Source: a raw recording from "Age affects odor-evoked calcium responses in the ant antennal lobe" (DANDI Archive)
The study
The authors image calcium in the antennal lobe of living clonal raider ants (Ooceraea biroi), comparing odour coding in about two-week-old (nurse-like) and two-month-old (forager-like) workers. Stimuli are five general odorants, two alarm pheromones (3% or 48% in paraffin oil) or paraffin oil alone.

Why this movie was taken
It is one recording of many, a solvent control in a 60-day-old worker. GCaMP6s, in Orco-positive olfactory sensory neurons, reports calcium in their axons in the glomeruli. Two-photon, right antennal lobe; up is lateral, right is anterior (the picture may be rotated or mirrored). Top row: mean of 4 planes 25-70 µm deep; bottom: 4 planes 85-130 µm deep. Left: fluorescence, contrast set per row; right: dF/F against the first 3 volumes (dark grey no change, brighter a rise, black a fall). 40 volumes, 1.21 s apart, 0 to 47.18 s; paraffin oil triggered 2.4 to 7.4 s. Pixel 0.385 µm. Only 8 of 33 planes are used, so other glomeruli are missed. Planes are aligned in x and y only: depth shifts can give flicker or mottling, and bleaching slow dimming; neither is corrected.

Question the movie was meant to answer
Does fluorescence in the lobe change when solvent alone is delivered, and if so when and where?

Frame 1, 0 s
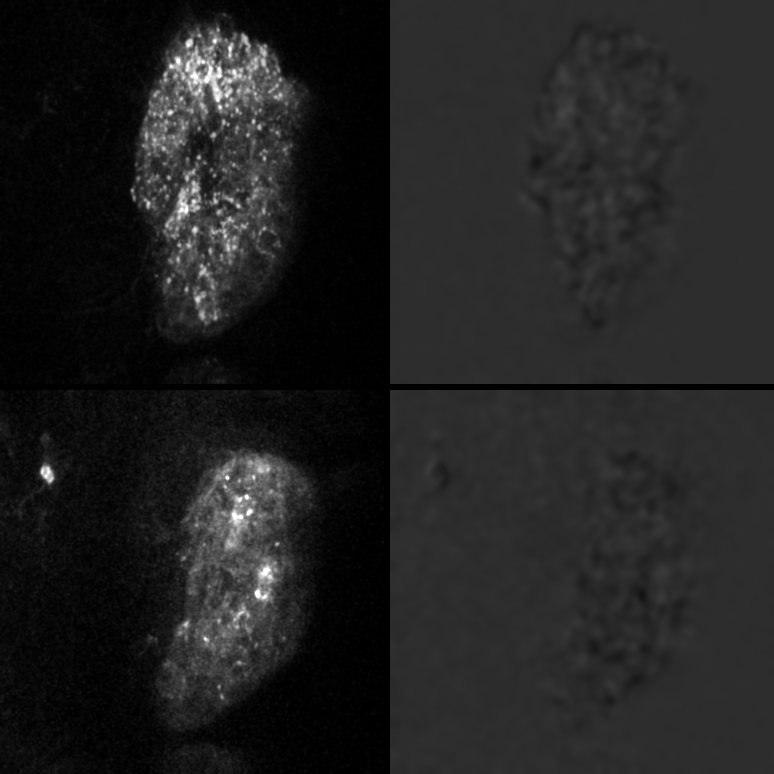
The olfactory sensory neurons of this 60-day-old worker are at rest, before any stimulus. Their cell bodies sit in the antenna, and their axons, filled with GCaMP6s, end in the glomeruli that make up this lobe. In insects generally, axons sharing an odorant receptor converge on the same glomerulus. An odorant opens receptor-Orco channels, spikes travel to the terminals, and calcium enters there, so an active glomerulus should brighten as a compact patch. Paraffin oil carries the odorants in other trials; here it tests whether solvent and its delivery alone recruit any of these axons.

Resting GCaMP6s fluorescence outlines the lobe at both depths. The shallower planes are densely speckled, probably with axonal swellings and terminals, though bright granules could also be indicator aggregates or autofluorescence. The deeper neuropil is smoother, with a few intense clusters; brightness here mixes indicator level with resting calcium, so it does not identify active glomeruli. Outside the deeper lobe, a bright body with a thin process resembles a cell, but its identity is uncertain.

The dF/F maps show only fine mottling, with no glomerulus-sized rise. This volume belongs to its own baseline, so near-zero change is expected, and the mottling probably reflects slight tissue movement and noise.

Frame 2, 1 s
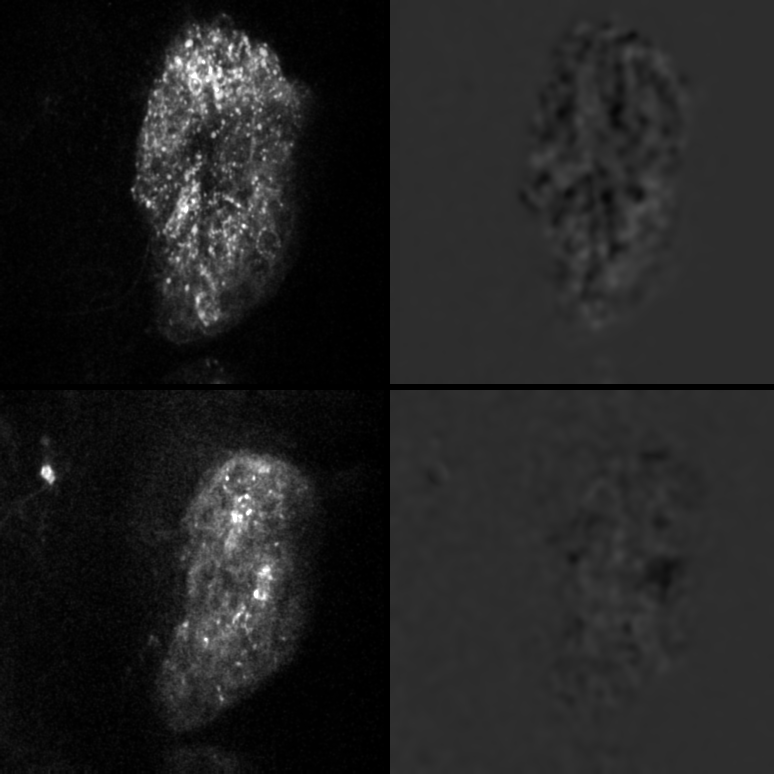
The sensory axons are still unstimulated, since the solvent is not triggered until 2.4 s, so any change now belongs to the lobe's spontaneous background. No glomerulus brightens strongly as a compact patch. In the shallower neuropil the dF/F mottling is stronger, with speckle-sized falls centrally and a patchy rise of roughly 10 to 15% toward the anterior-medial side. Opposite changes side by side suggest bright swellings moving in or out of the sampled depths, rather than calcium entering one receptor's set of terminals. The cell-like body outside the deeper lobe supports this: its thin process now looks different while the body stays put, as expected if the tissue shifted slightly in depth.

One compact fall of about 11% is less like the mottling: it lies beside the intense cluster in the anterior part of the deeper lobe. Those axons might be ending a spontaneous calcium transient, but a depth shift across such bright structures could look the same. Together these changes measure the pre-stimulus variation against which any solvent response must be judged.

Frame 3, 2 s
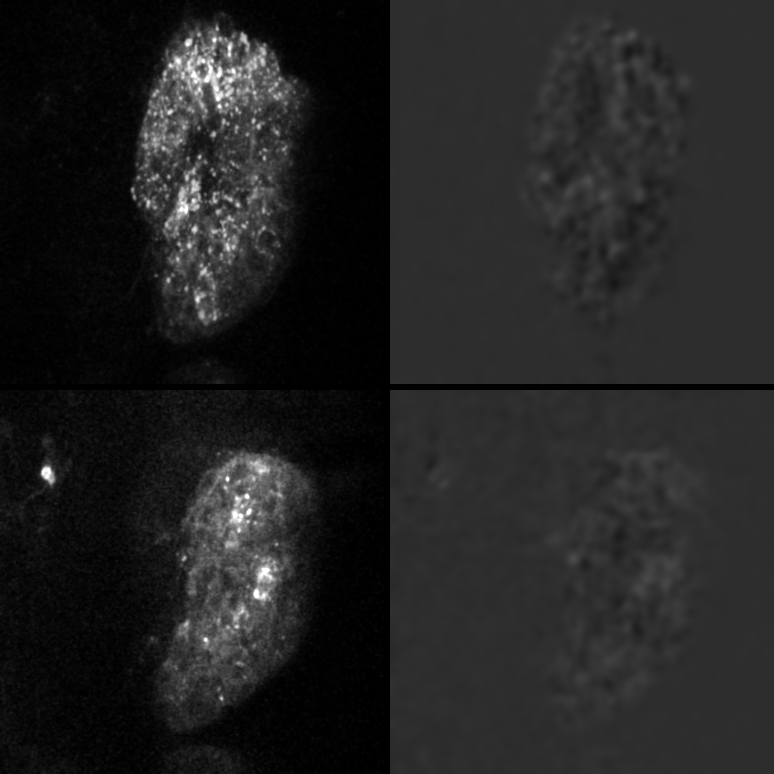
The sensory axons still show no recruited glomerulus. This volume starts at about the moment the solvent is triggered, so the vapour has probably had little or no time to reach the antenna, open receptors and drive spikes to the terminals. It is best read as the last resting volume. In the shallower neuropil the rises and falls have weakened but remain speckle-sized and intermixed, which fits tissue shifting back toward its average depth better than calcium entry into one set of terminals.

Beside the deeper lobe's anterior cluster, the compact fall has reversed to a faint rise. That weakens my earlier suggestion of an ending transient, because axons whose calcium was decaying should have stayed low. A brief depth shift is likelier, though a short dip in spontaneous firing is possible. Since this volume also helps define the baseline, one low volume makes the others look slightly high, so the faint rise is not evidence of activation.

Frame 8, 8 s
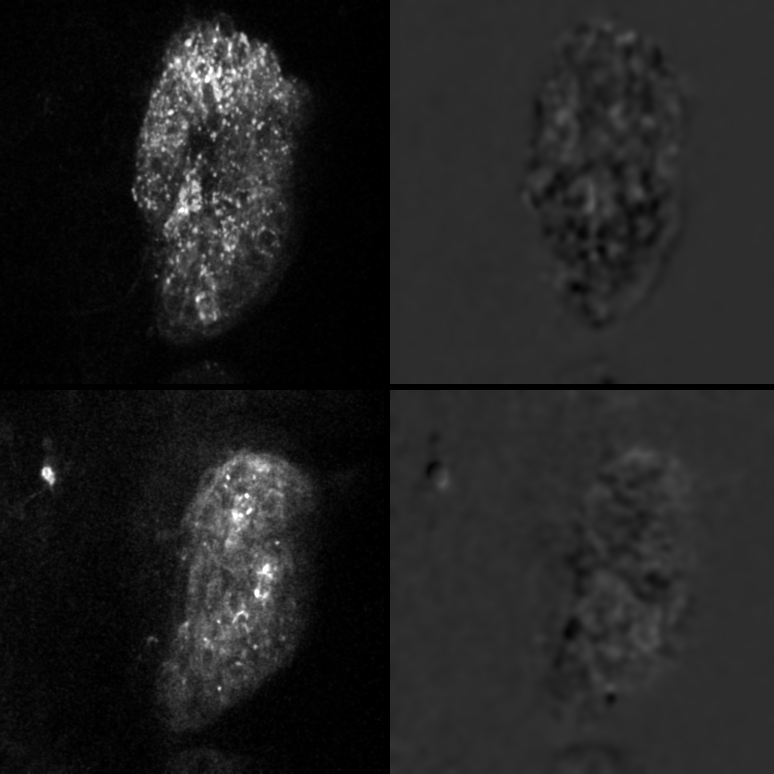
The sensory axons pass through the whole solvent period without a convincing calcium response. Sustained firing during a 5 s stimulus should load one receptor's terminals together, and GCaMP6s decays slowly enough to keep that glomerulus bright across several volumes. Instead, the deeper lobe's faint, broad rise in its medial half appears at 4 s, nearly vanishes at 5 s and partly returns at 8 s, with falls at the anterior cluster and at two places on the posterior edge. The more lateral of those, a small spot at the margin, rises by about 20 to 25% at 6 to 7 s, then drops below baseline at 8 s. It has a plausible time for a response, but reverses too fast for one.

Tissue moving in depth explains this better. The cell-like body shows a paired rise and fall at 5 to 6 s, reversed at 8 s, and arc-shaped structures sharpen in the deeper lobe at 4 and 8 s. The shallower mottling peaks at 6 s, its falls deepest medially and anteriorly, the reverse of the 1 s pattern. The recurring anterior fall further weakens the idea of an ending transient; reduced firing cannot be excluded.

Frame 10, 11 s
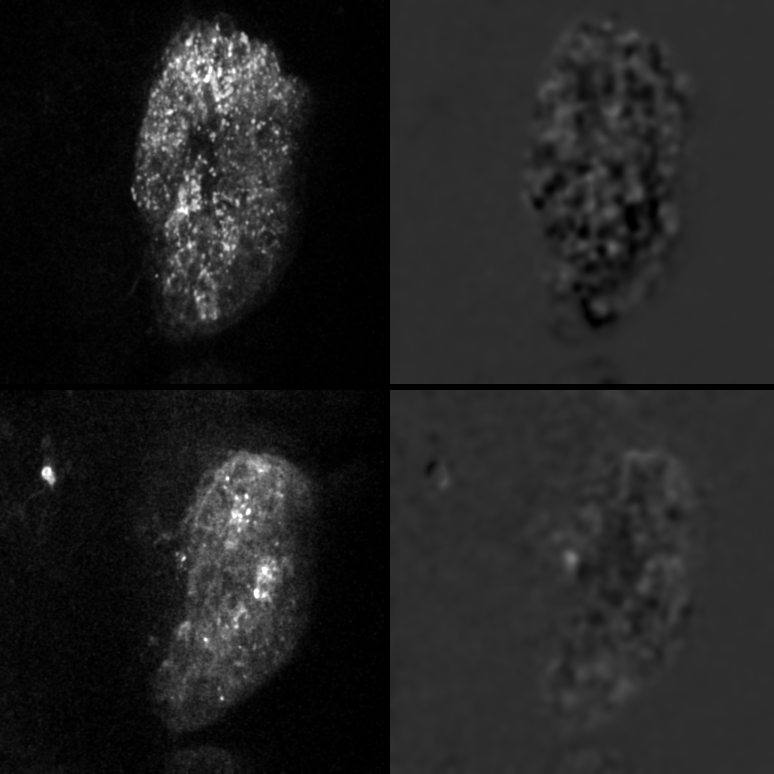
The sensory axons still show no convincing recruited glomerulus about 3.5 s after the solvent trigger ended, a time when a slow or offset response could still appear. The best candidate is the small spot at the posterior edge of the deeper lobe, which brightened at 6 to 7 s, was below baseline at 8 to 10 s and is up by about 36% at 11 s. Its rise again coincides with a cluster of bright granules in view at the neuropil margin, so terminals or other labelled structures have probably moved back into the sampled depths. A local calcium transient remains possible, and would need to persist while the surrounding anatomy stays constant.

That anatomy changes at the same moment: the arc-shaped structures lose their outlines, the fall at the anterior cluster gives way to a faint rise, and the separate medial-posterior fall disappears. In the shallower neuropil, ring-like outlines blur while falls deepen anteriorly and at the medial tip, much as at 6 s. Such simultaneous, opposite changes fit another depth shift better than odour-driven excitation or inhibition of particular axons.

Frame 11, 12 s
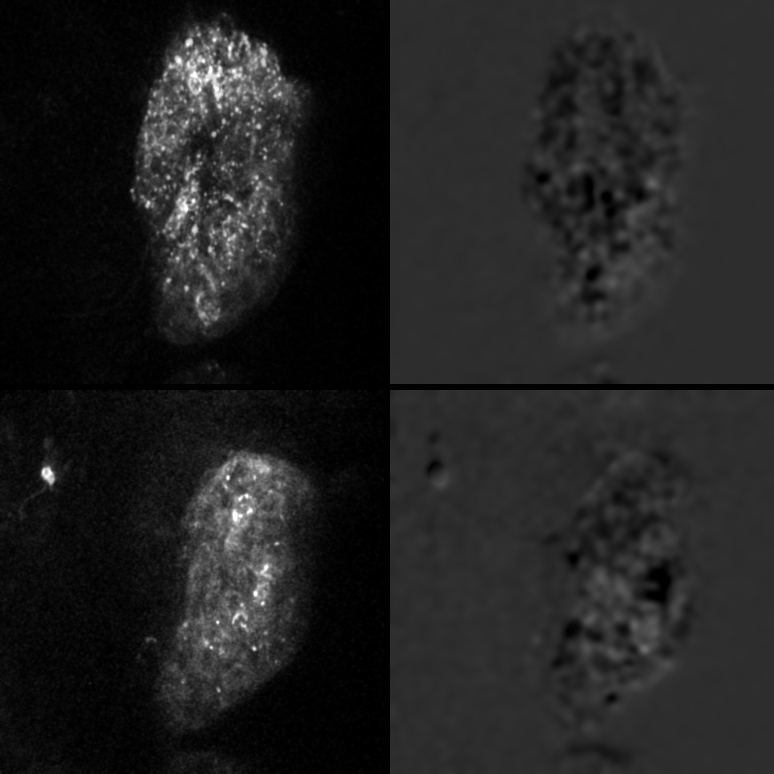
The sensory axons still show no recruited glomerulus, and the posterior-edge candidate from 11 s fails the persistence test: within one volume its rise becomes a fall, and the marginal granules vanish with it. Terminals clearing a calcium load through GCaMP6s, a slow indicator, would more likely fade toward baseline over several volumes than drop to about 20% below it in 1.2 s, so labelled structures probably left the sampled depths.

The tissue appears to have crossed to the other side of its baseline position. In the deeper lobe the arcs reappear, the cell-like body's process is clearer, and the anterior cluster darkens while a broad, patchy rise returns medially beside it, as at 4 and 8 s but more strongly. In the shallower lobe the anatomy and the pattern of change instead resemble the 1 s volume: falls appear centrally, a rise returns anterior-medially, and the dark rim at the medial tip disappears. A pattern already present before the solvent favours repeated depth movement, perhaps from the living ant's own body movements, over inhibition of one axon group and excitation of another.

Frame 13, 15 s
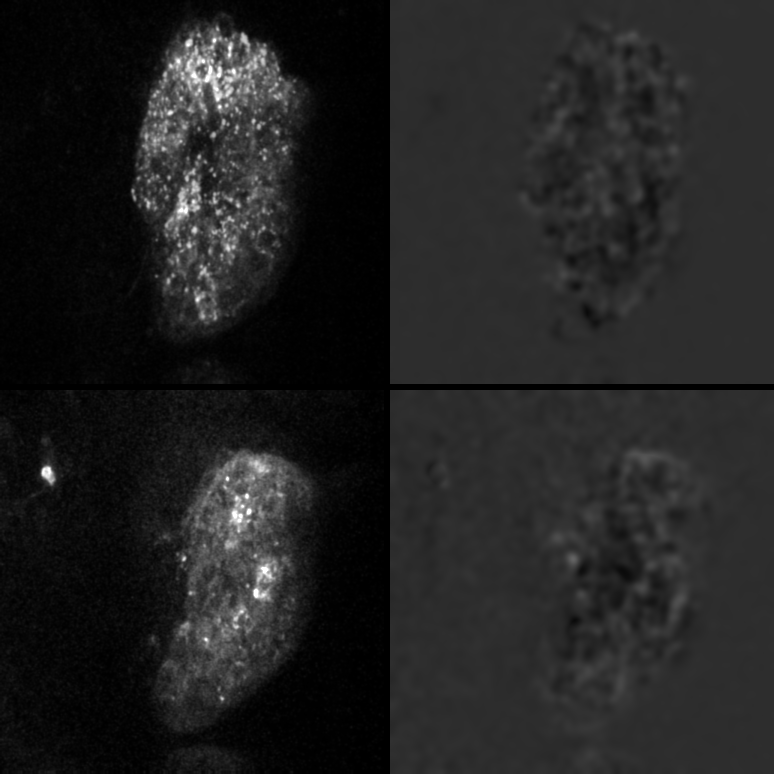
The sensory axons still show no recruited glomerulus about 7 s after the solvent trigger ended. At 13 s the 12 s pattern persists but weakens: the anterior cluster stays low and the medial rise faint, while the arcs remain visible. By 15 s that pattern has broken up. The anterior cluster shines again in the raw fluorescence with its large fall gone, the arcs lose their outlines, and patchy falls replace much of the medial rise. A cluster regaining most of its baseline brightness as the anatomy changes is better explained by labelled axons returning to the sampled depths than by release from inhibition.

The posterior-edge spot rises again by about 20%, together with its marginal granules, as at 6 to 7 s and 11 s. This third pairing strengthens the displacement reading, although spontaneous activity in those structures is not excluded. In the shallower lobe, the central falls largely clear while the dark medial rim returns, so the tissue probably shifted at both depths.

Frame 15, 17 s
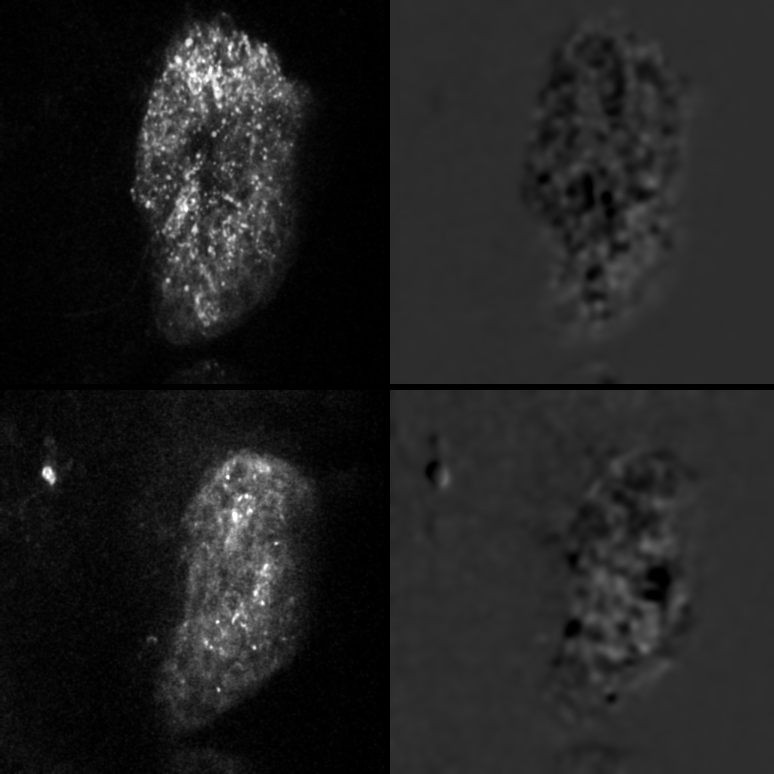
The sensory axons still show no recruited glomerulus about 9.5 s after the solvent trigger ended; the lobe has probably shifted in depth again. At 16 s the deeper anatomy barely changes and the posterior-edge spot climbs further, to about 37%. A rise lasting two volumes would alone be compatible with a slow calcium transient, but at 17 s the spot drops to about 20% below baseline within one volume and its granules are lost, so these labelled structures more likely left the sampled planes.

The rest of the lobe changes in the same step. The anterior cluster gives way to a row of finer spots and a deep fall, a broad medial rise returns, and the cell-like body shows a paired fall and rise. In the shallower lobe, falls deepen at 16 s, then the dark medial rim clears as central falls appear. This largely repeats the 12 s state at both depths, which favours recurring displacement over odour-evoked activity, although small calcium changes could be hidden beneath it.

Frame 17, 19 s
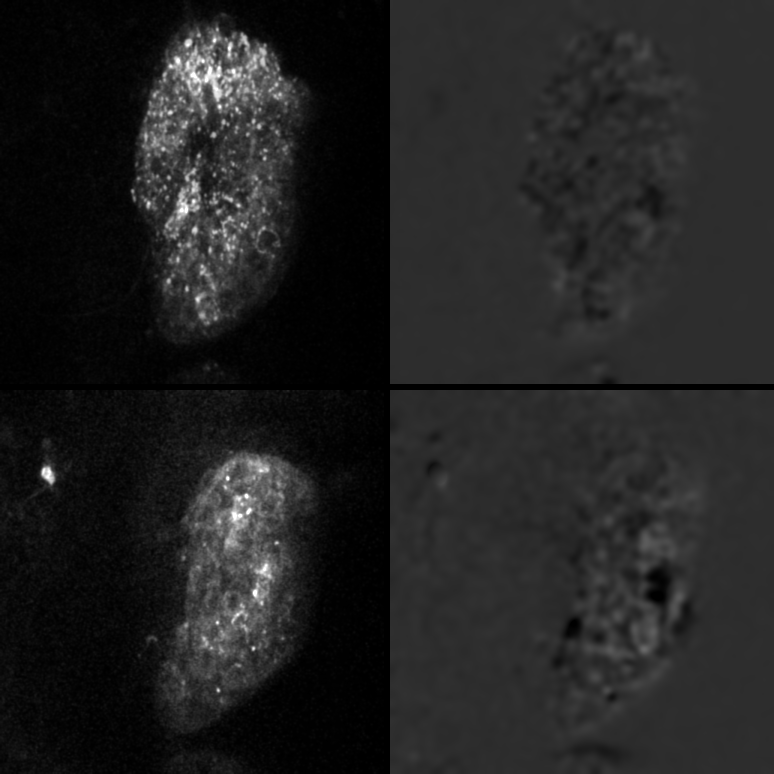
The sensory axons still show no convincing recruited glomerulus about 11 to 12 s after the solvent trigger ended. In the shallower lobe, the central falls persist at 18 s beside a broad medial-anterior rise, then both largely clear by 19 s as a ring-like outline sharpens near the anterior-medial edge. Calcium bound to GCaMP6s would rarely clear and recover across so many terminals in one volume, so this tissue has probably moved back toward its baseline depth. The cell-like body's paired fall and rise weakens too.

The deeper lobe has followed only in part. The posterior-edge spot recovers from about 20% below baseline to within 10% of it, but the anterior cluster and the separate medial-posterior site stay more than 20% low, so the displacement is probably uneven; sustained low firing in those axons is not excluded. A compact rise just lateral to the anterior cluster becomes clearer over these volumes, reaching about 15%. Its position against the deep fall suggests shifted bright structures, but it is a candidate for local calcium entry if it outlasts that fall.

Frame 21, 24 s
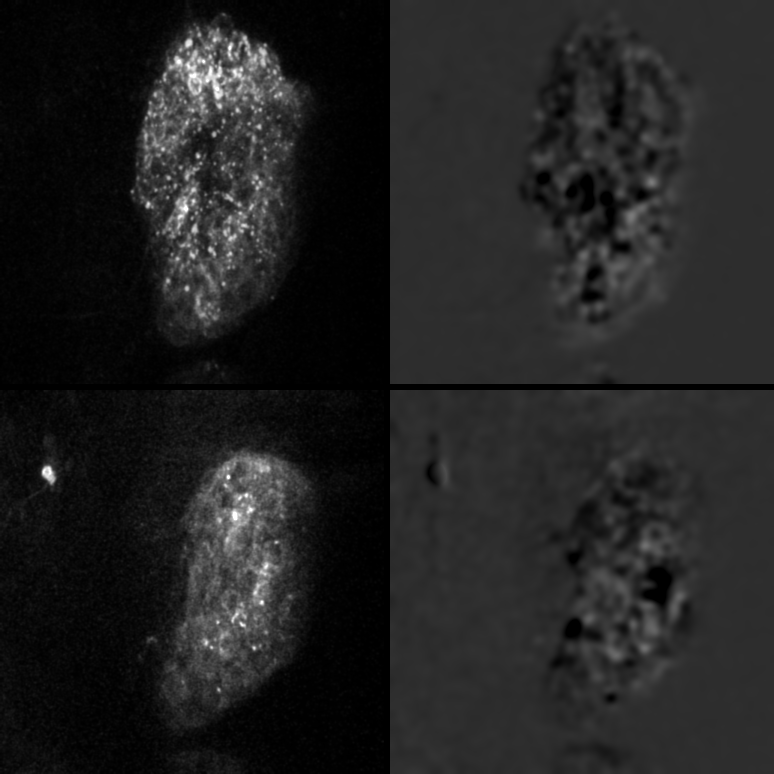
The sensory axons still show no convincing recruited glomerulus about 17 s after the solvent trigger ended. The compact rise lateral to the deeper lobe's anterior cluster lasts, but has not passed its test, because the neighbouring fall lasts too. It weakens to about 10% as that fall lessens at 21 to 22 s, when the cluster's bright terminals or swellings return in the raw fluorescence, then sharpens into a ring-like outline at 23 to 24 s as the fall deepens. Bright structures moving in depth would link the two sites this way; slow calcium entry is less likely but possible.

The posterior-edge spot and the cell-like body follow the same sequence: the spot recovers slightly above baseline at 21 to 22 s, then falls to about 20% below it. The medial-posterior site stays low throughout. The shallower lobe shifts strongly later: the anterior-medial ring weakens at 23 s and is lost at 24 s, when deep central and medial falls stand beside compact anterior-medial rises. This mixed, late change is probably another, larger displacement, not solvent-driven inhibition, though calcium changes could be masked.

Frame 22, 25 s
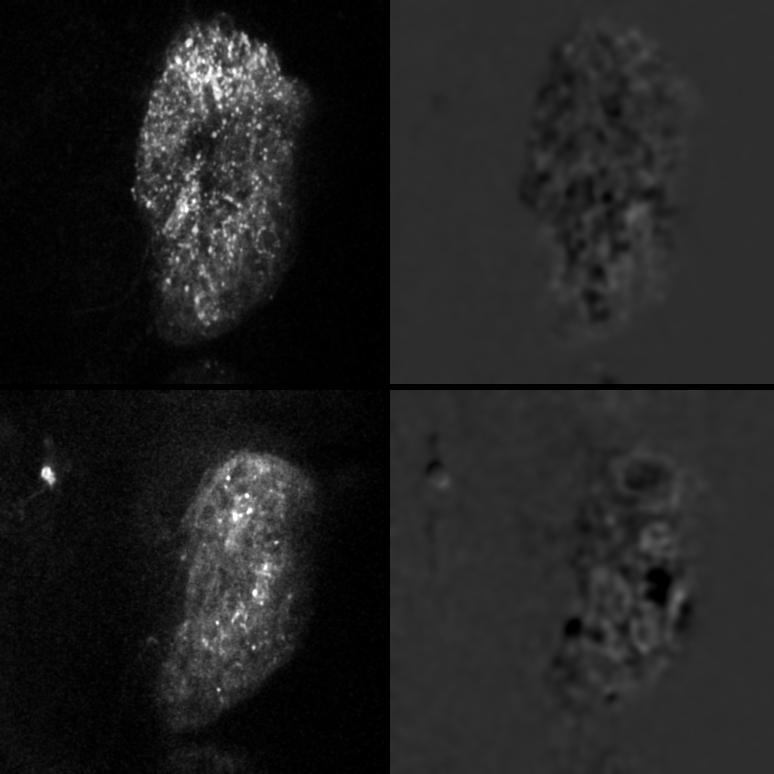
The sensory axons still show no convincing recruited glomerulus about 18 s after the solvent trigger ended. In the shallower lobe, the deep central and medial falls shrink within one volume while the anterior-medial ring sharpens again. Recovery of so many terminals together with the anatomy supports a transient displacement at 24 s rather than inhibition. One compact rise in the anterior-medial part, near 18%, outlasts the surrounding mottling; it could be local calcium, but it lies beside shifting structures and needs to persist.

The deeper lobe returns only in part: the posterior-edge spot recovers to near baseline, while the anterior cluster and the medial-posterior site remain low and arcs in the neuropil stay clear. Its dF/F pattern includes rings with darker centres, notably near the lateral end and just lateral to the anterior cluster. Calcium loading throughout a glomerulus should brighten its interior too, so these rings probably mark shifted glomerular outlines, although rim-restricted terminals are not excluded. A thin rise paired with a fall along the anterior margin, and the cell-like body's changed orientation, are likewise what movement would produce.

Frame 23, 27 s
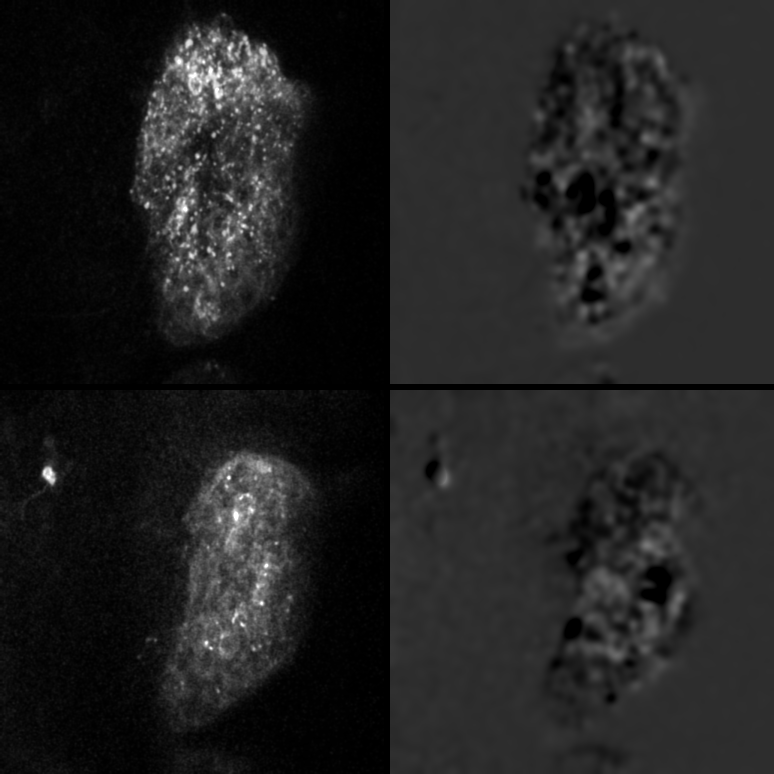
The sensory axons still show no convincing recruited glomerulus about 19 s after the solvent trigger ended; the lobe has probably been displaced again, now strongly at both depths. In the shallower lobe, deep falls return centrally and toward the medial tip, and small ones appear at the posterior edge, with a mesh of rises between them. An elongated bright structure near the centre breaks into separate spots and the anterior-medial ring is lost, so the falls more likely mark labelled axons leaving the sampled depths than inhibition. The compact anterior-medial rise from 25 s persists within this mesh and strengthens to about 25%, joined by a second one lateral to it. Growing as the falls deepen, it is better explained by shifted structures than by local calcium entry.

In the deeper lobe, the anterior cluster is reduced to a row of fine spots and stays low, both posterior-edge sites are about 25% or more below baseline, and a broad medial rise replaces much of the ring pattern. That rapid change weakens rim-restricted calcium as its explanation. New ring-like outlines in the raw fluorescence and the cell-like body's clearer process also indicate shifted anatomy, although small calcium signals could be masked.

